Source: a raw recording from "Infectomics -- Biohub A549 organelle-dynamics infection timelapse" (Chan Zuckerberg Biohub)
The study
Live A549 human lung adenocarcinoma cells carrying fluorescent reporters are imaged in 3D over time on Mantis, a combined label-free and light-sheet microscope, to follow organelles with and without flavivirus infection. With this marker the archive lists 30 dengue virus fields (MOI 5) and 6 uninfected fields.

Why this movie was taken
It is one of many fields collected in the same way, not chosen for what it shows, and may be uneventful. The archive labels it dengue virus, MOI 5, but this is doubtful: the well may be an uninfected control. Wells of row C may have had an unrecorded treatment, so comparing rows is unsafe. Left panel: green, SEC61B (endoplasmic reticulum); magenta, pAL40 (viral infection reporter). From general knowledge, not the record, such sensors are anchored in the endoplasmic reticulum and enter the nucleus once cut by the viral protease. Right panel: label-free phase of the same field, one plane. There are 67 frames, 30 min apart, nominally 3 to 36 h after infection; 0.227 µm per pixel. Fluorescence is a projection that may not span the whole cell depth, shown at gamma 0.7 with fixed contrast; the brightest parts can saturate. Bleaching, drift and focus are not corrected.

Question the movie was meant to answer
Do the endoplasmic reticulum, the infection reporter's location and brightness, or the cells' shape and number change over time, and if so in which cells and when?

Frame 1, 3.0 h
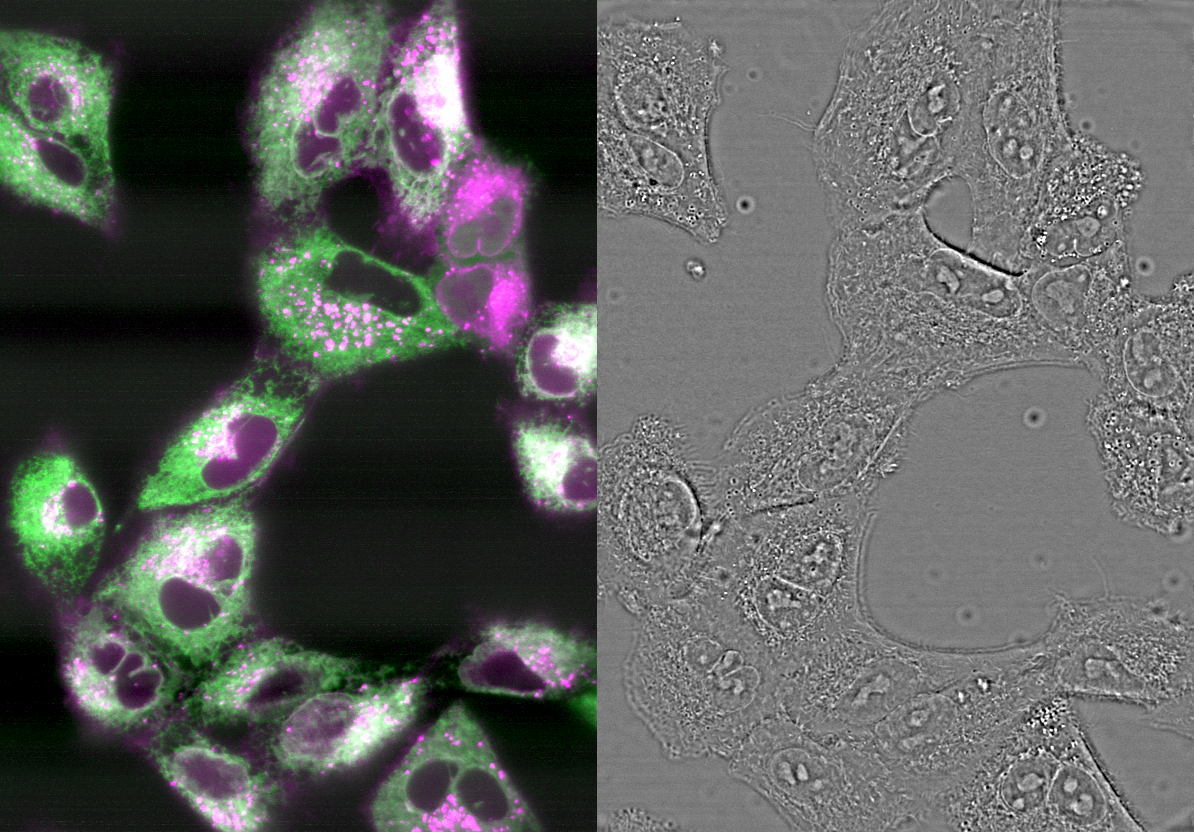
These A549 lung carcinoma cells are spread in loose islands, their endoplasmic reticulum (ER) marked by SEC61B, a subunit of the channel that passes new proteins into or across the ER membrane. The ER is continuous with the nuclear envelope; here it outlines the nuclei, is dense beside them and thins into a tubular network at the cell edges. Dengue virus makes its polyprotein and replicates its RNA on this membrane, so infection could remodel it. If pAL40 is a typical ER-anchored sensor, viral protease would release its fluorescent part into the nucleus.

At 3 h the reporter is mostly cytoplasmic, overlapping the perinuclear ER and filling many puncta, perhaps lysosomes or reporter aggregates. Most nuclei are dark apart from a faint haze, so there is no clear sign of cleavage. Two adjoining cells carry strong reporter but little SEC61B; their nuclei are brighter than most yet dimmer than their cytoplasm, which probably reflects uneven expression and is not evidence of infection. Phase shows flat, attached cells with distinct nucleoli, and several have paired or lobed nuclei, common in this cancer line. This is the baseline: early infection and no infection would look alike, and the well's label is uncertain.

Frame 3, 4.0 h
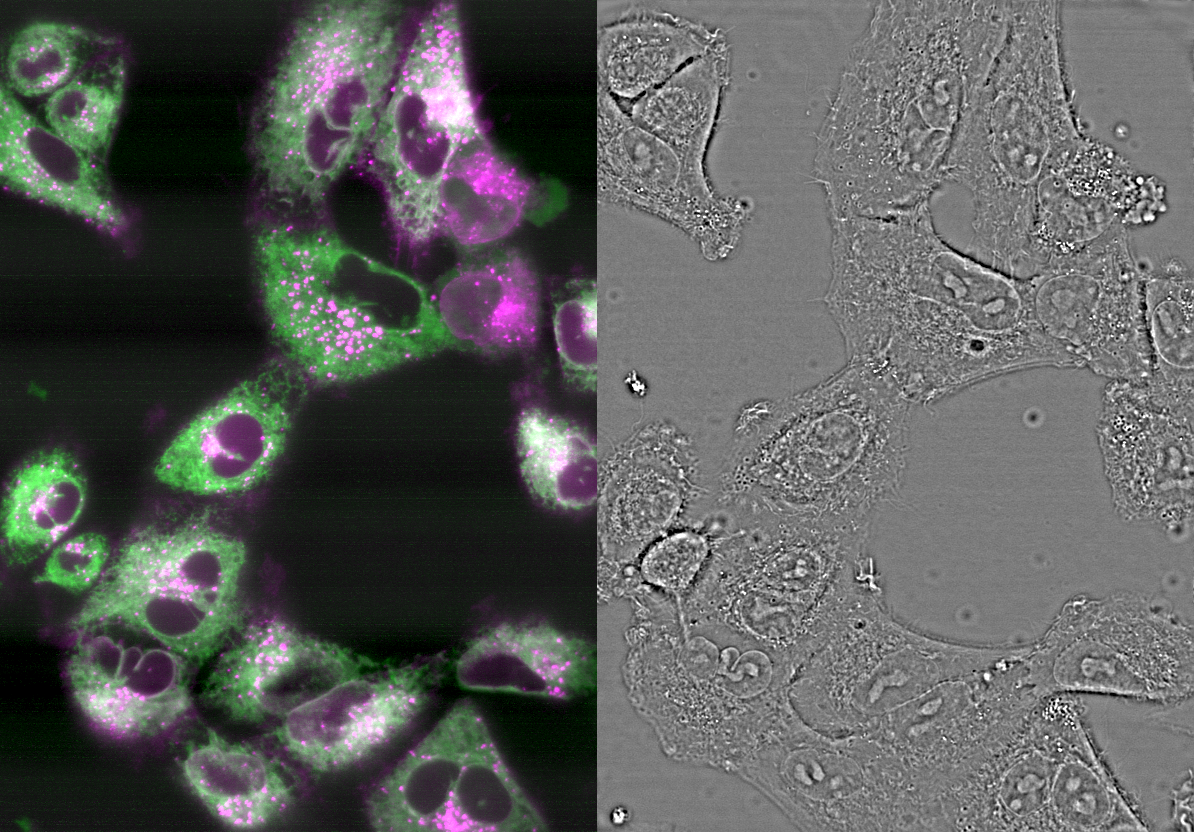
Two cells have gone through mitosis in about an hour, one in the upper-left island and one at the left of the lower group. At 3.5 h both had rounded up, bristling with retraction fibres that kept them anchored, and their smooth nuclear outlines had become ragged gaps in the SEC61B signal. This fits the nuclear envelope breaking down and merging into the ER while chromosomes and spindle exclude most of that membrane. By 4 h each has become two cells with enclosed nuclei again. The lower pair is unequal: one daughter is large, already flattening and has a lobed nucleus, while its sister is small and still rounded, so chromosomes may have segregated unevenly.

Reporter remains in the cytoplasm and puncta of nearly all cells, with no new nuclear accumulation. Division this early shows the cells are healthy but does not exclude infection. The blebbed fragments beside the upper reporter-rich cell carry SEC61B with little reporter, so they are probably debris from another, dying cell.

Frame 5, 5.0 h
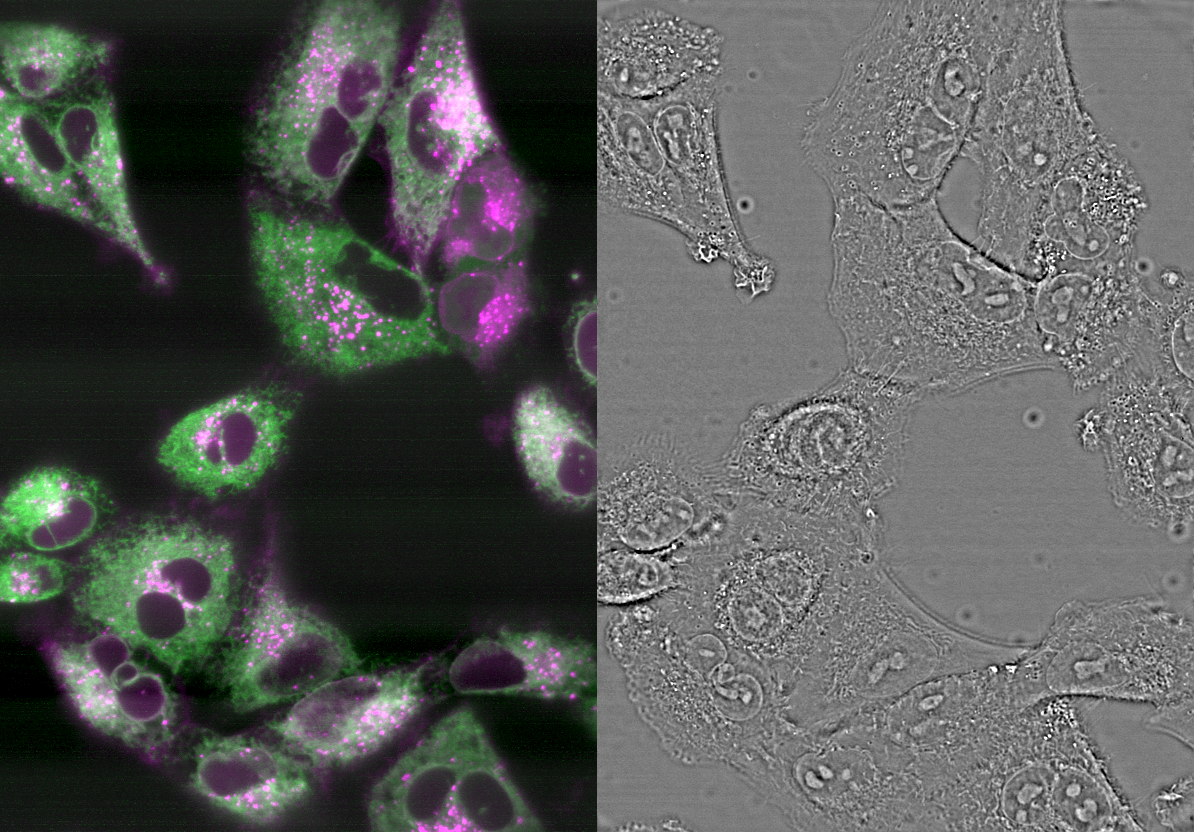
The new daughter cells are leaving mitosis: they re-spread while their nuclei expand, as expected when chromatin decondenses and nuclear import resumes. In the lower pair, the larger daughter's lobed nucleus has filled out into an oval crossed by a SEC61B line, probably a deep envelope fold between lobes. Its small sister has flattened against it, so it survives so far. In the upper-left island, one daughter now has a smooth oval nucleus beside its neighbour's.

An interphase cell in the lower group has also changed nuclear shape. Its folded lobes now look like two large compartments and a small one, probably as its cytoskeleton pulls on a pliable nucleus while the cell elongates; thin bridges may still join them.

The two reporter-rich cells hold reporter in bright clusters beside dimmer nuclei, with the upper cell flatter in phase. Their reporter has faded by about a sixth in an hour, but so has the rest of the field, so the loss is probably bleaching; the clusters perhaps reflect lysosomes or aggregates. No cell shows new nuclear accumulation, and the ER elsewhere keeps its normal network.

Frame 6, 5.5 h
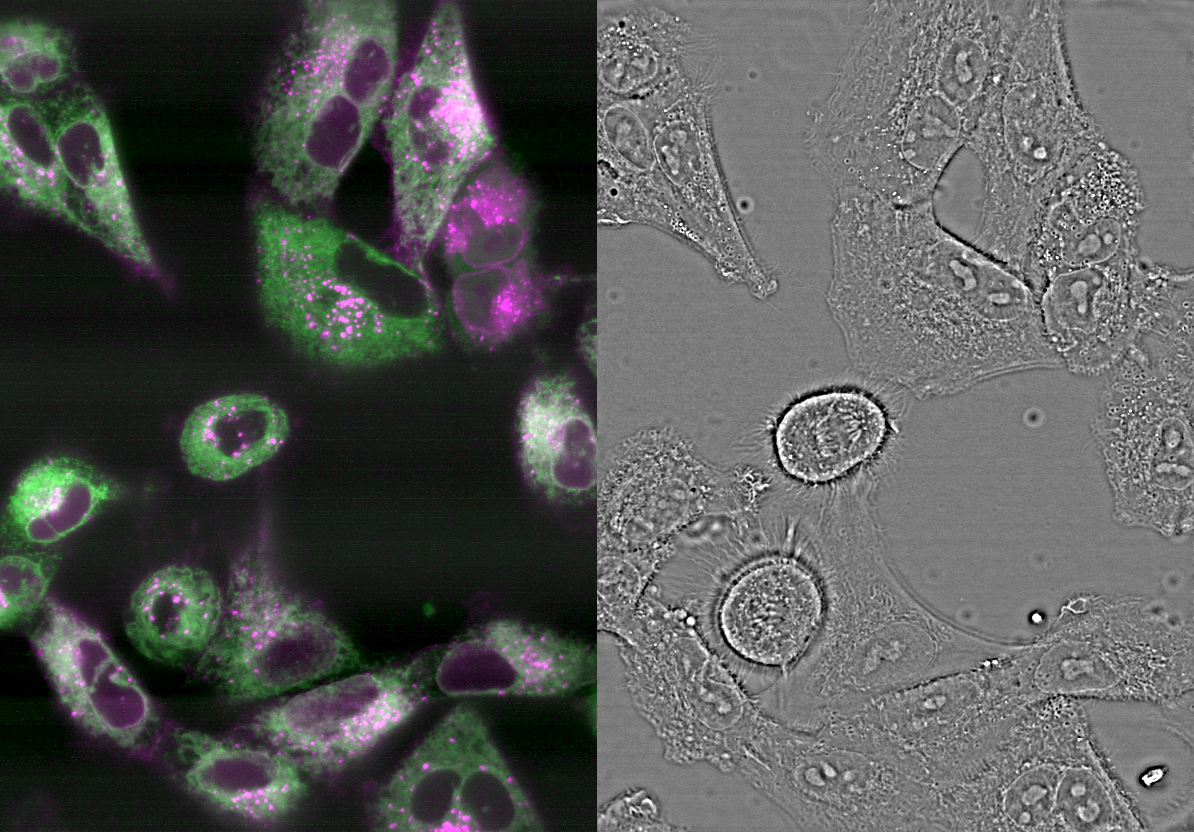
Two more cells have entered mitosis within half an hour: the isolated central cell and, below it, the large cell with two nuclei or deeply separated lobes. Both have pulled in and rounded up on retraction fibres, and their sharp nuclear outlines have been replaced by an irregular central space that largely excludes SEC61B. The ER now surrounds this space, in the lower cell as curved, layered profiles that are probably mitotic cisternae, while reporter puncta gather around the presumed spindle. Phase shows dense, banded material inside, probably condensed chromosomes, but the exact stage is unclear. The lower cell's two compartments have merged into one space, so all its chromosomes may share one spindle; if it was binucleate, that raises the risk of multipolar division.

The lobed interphase nucleus nearby now looks continuous around a deep fold, supporting connected lobes over separate nuclei. The small daughter's nucleus has enlarged, as expected in early G1. No interphase nucleus has clearly gained reporter.

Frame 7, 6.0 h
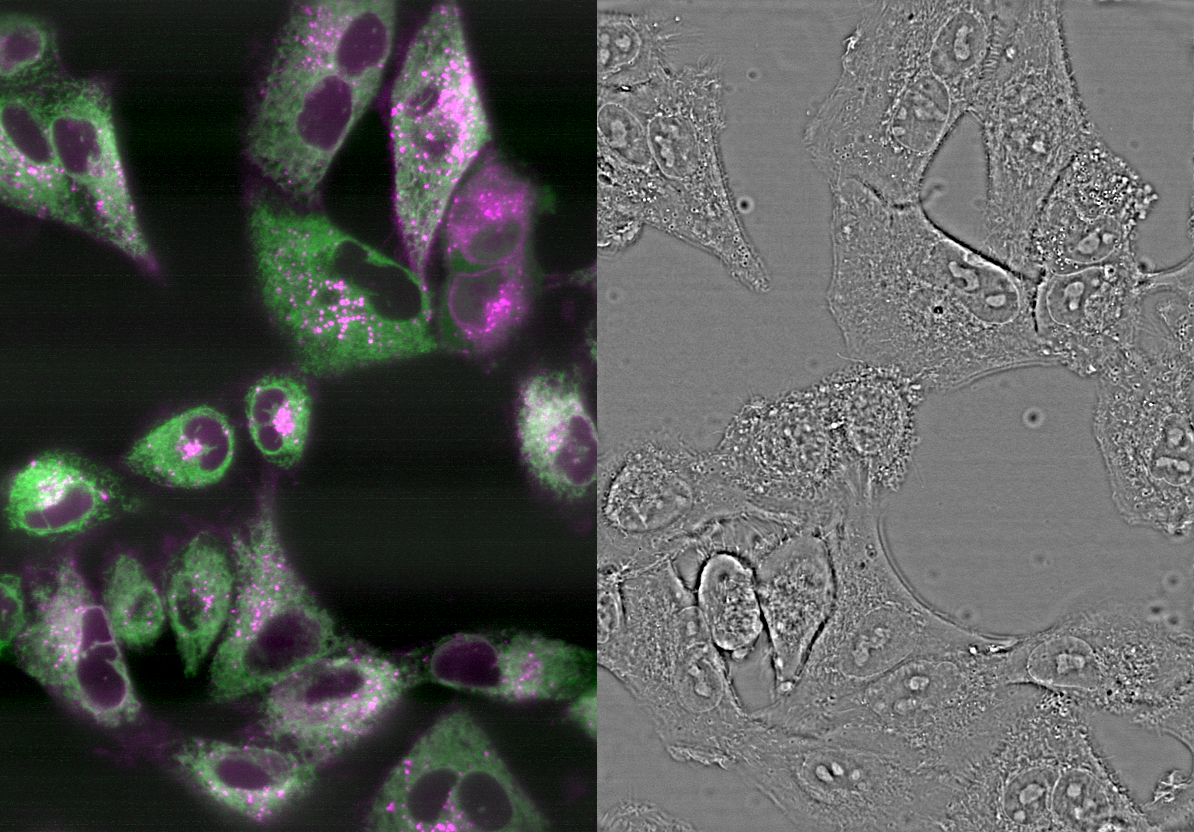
Both mitotic cells have completed division within half an hour, each leaving two daughters, so the lower cell shows no multipolar split despite its earlier paired or lobed nuclear profile; uneven chromosome segregation remains possible. The central cell's daughters are further along: they have re-spread in phase, and SEC61B again outlines their nuclei, as expected once ER membrane has rewrapped the decondensing chromosomes. Their nuclei curve around a tight cluster of reporter puncta, probably lysosomes or aggregates drawn to the centrosome, and inward SEC61B lines suggest envelope folds. The lower daughters are still narrow and thick, with nuclei poorly outlined, perhaps because they are less flattened or lie outside the best focus.

In the lobed interphase cell, SEC61B partitions again separate the compartments, so my reading of a continuous nucleus is uncertain. The reporter-rich cells' clusters have partly dispersed, weakening the idea of progressive aggregation. Reporter still has not clearly accumulated in any nucleus.

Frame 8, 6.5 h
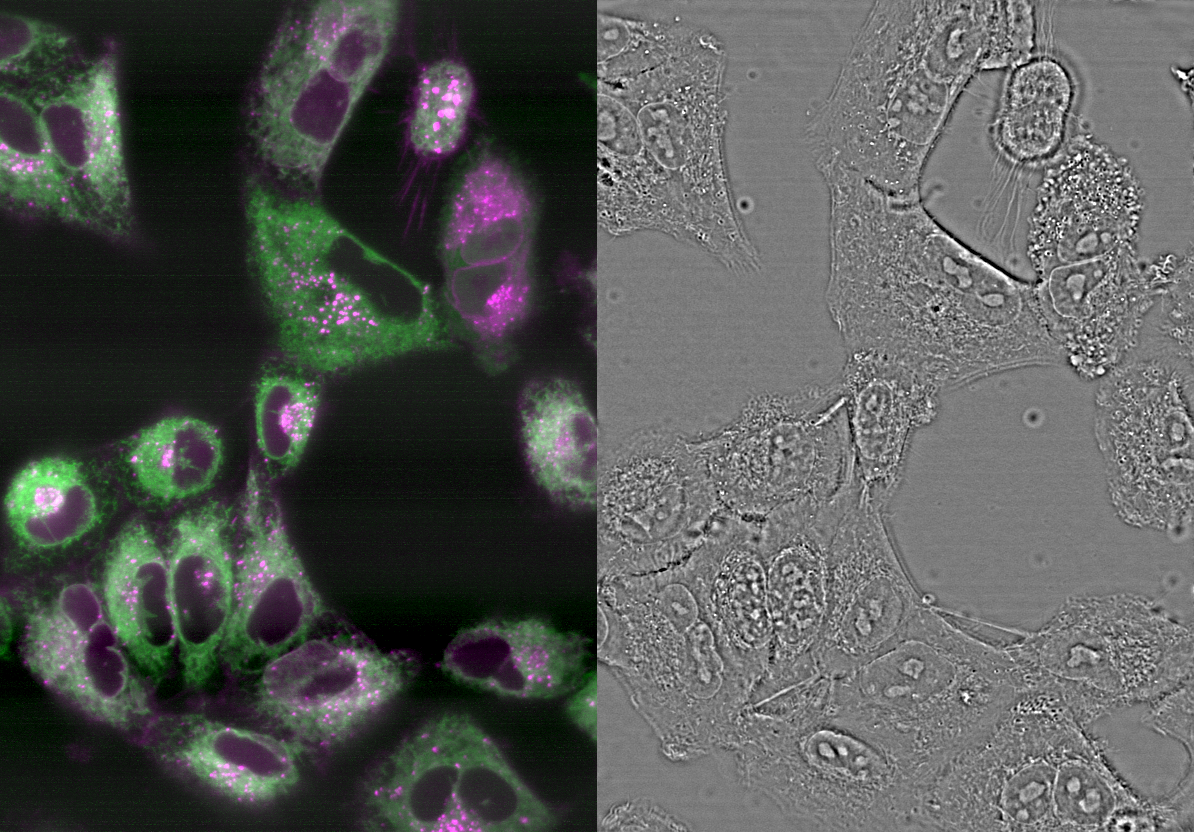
The spindle-shaped cell above the reporter-rich pair has rounded up within half an hour, probably entering mitosis. It has pulled into a compact oval, with retraction fibres marking its former footprint. No nuclear outline or chromosome pattern is clear, so its stage is uncertain; the smooth, unblebbed surface argues against apoptosis. The fibres carry pAL40 but almost no SEC61B, so some reporter probably sits in the plasma membrane or cytosol, while its rim around the reporter-rich cells' nuclei fits an ER or nuclear-envelope pool. Reporter is therefore probably not confined to the ER.

The lower daughters from the last division have caught up: they have spread side by side, with large, elongated nuclei now sharply bounded by SEC61B, consistent with nuclear rebuilding in early G1. In the right-hand central daughter, the tight puncta cluster is loosening beside a crescent nucleus, as expected when organelles redistribute after division. No interphase nucleus has clearly gained reporter, so there is still no sign of protease activity.

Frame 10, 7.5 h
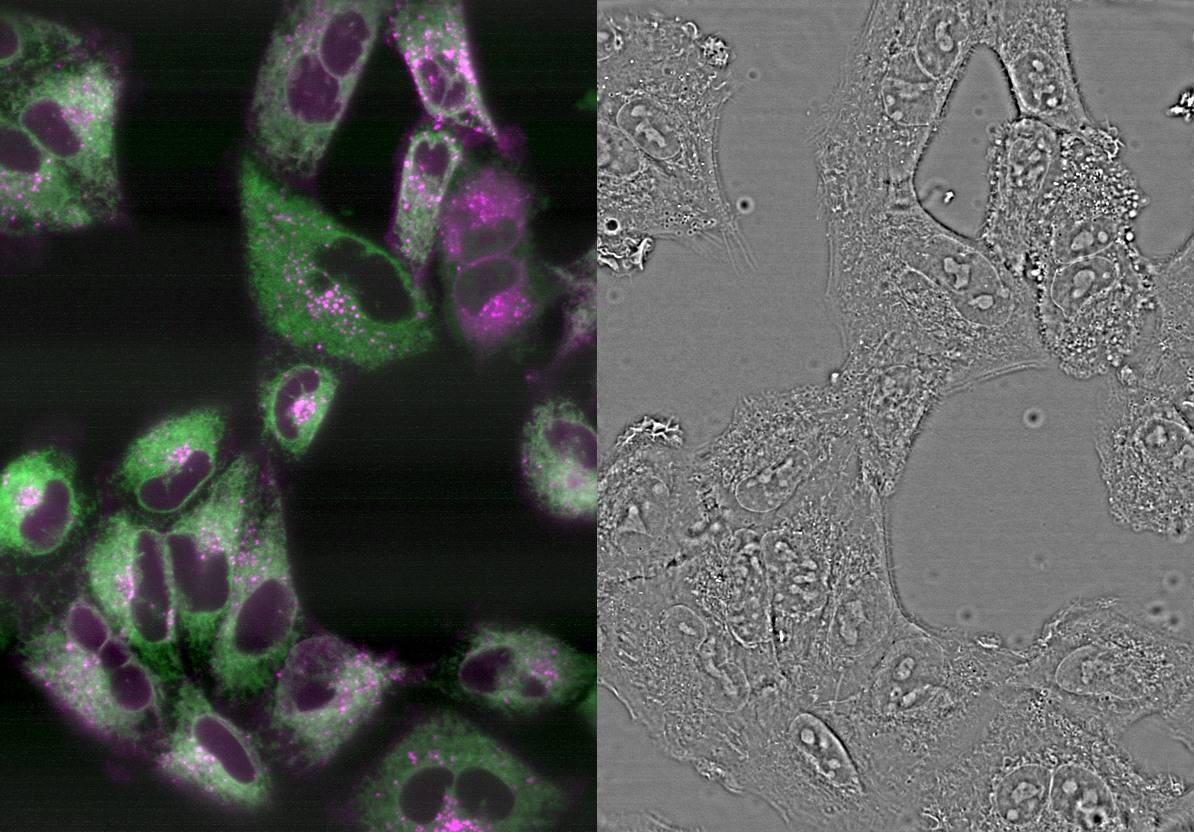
The rounded cell above the reporter-rich pair was indeed in mitosis: it completed division within half an hour, and by 7.5 h its two daughters have nuclei outlined again by SEC61B and several nucleoli in phase. They re-spread in opposite directions, the lower one into ground where the mother's retraction fibres had been, so these fibres probably guided reattachment. Each inherited reporter puncta and the mother's strong reporter signal, as expected if organelles are shared out at division. The indented or partitioned nuclei probably reflect incomplete smoothing of the rebuilt envelope.

Among the earlier central daughters, the left-hand nucleus has become a smoother bean with only short SEC61B inward folds, while its sister keeps branching folds beside a puncta cluster, so envelope remodelling proceeds unevenly. The upper-left island has pulled in one corner, leaving fine fibres.

This is the fifth division noted since 3 h, so the population is still cycling. Reporter remains outside nuclei, and the ER shows no infection-like remodelling.

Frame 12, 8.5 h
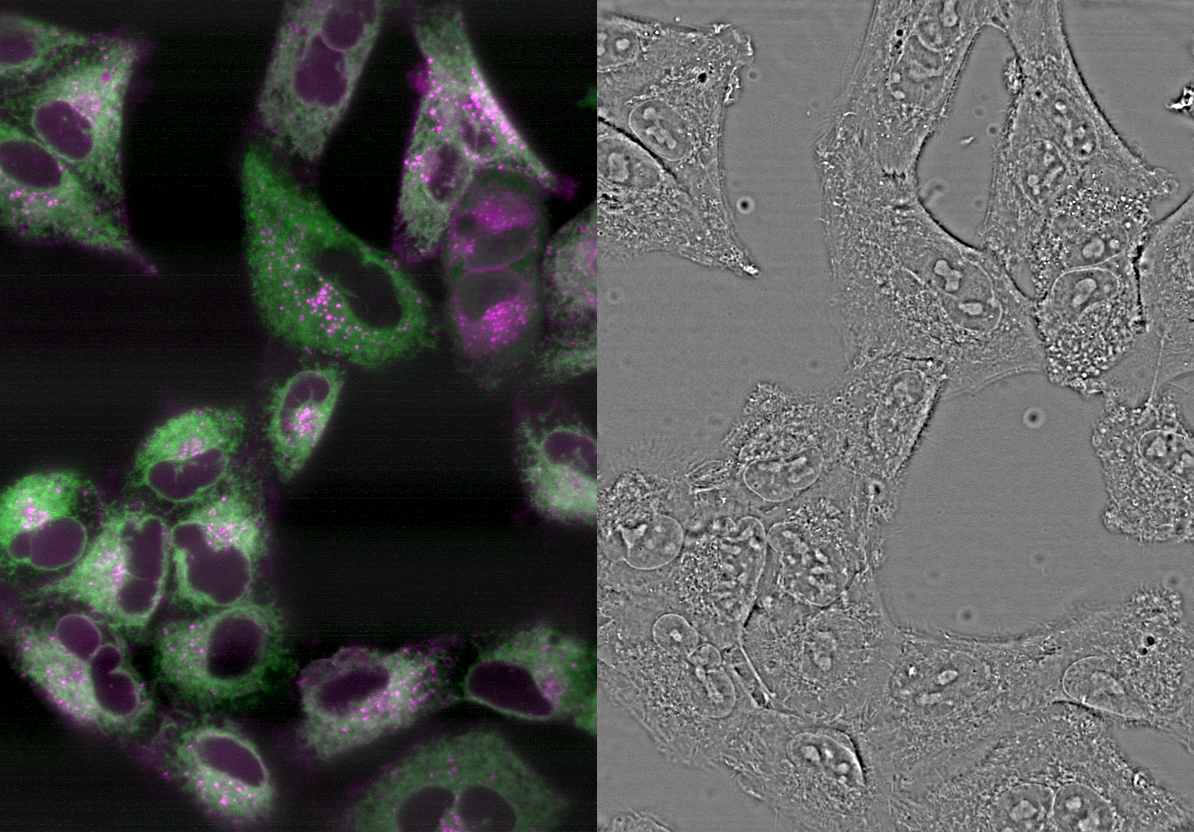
The cells have moved from dividing to re-spreading and crawling: no new mitosis appears, while edges and nuclei shift on a half-hour scale. The two newest daughters, beside the reporter-rich pair, have broadened and come back together, with adjacent nuclei under a shared triangular outline. They look flatter in phase, as expected once adhesions are re-established in early G1. On the pair's other side a new cell has entered from the field edge. At 8.0 h the lower reporter-rich cell pushes a blebbing tongue into the central gap, and by 8.5 h it has flattened into the cell edge, so this was a brief protrusion and not death.

In the lower group, the cell with the smooth oval nucleus has withdrawn its long upper extension and become compact. The neighbouring daughter's nucleus has changed from a narrow column to a broad kidney shape, with puncta gathered in its notch. Probably traction and neighbour contacts are reshaping a soft nucleus around the centrosomal region. In the upper-left island, the retracting corner has become a pointed tail, suggesting polarised spreading or migration.

The central right-hand daughter's puncta cluster stays compact. Nuclear reporter stays a faint, even haze, and the ER network is unchanged, so neither marker indicates infection.

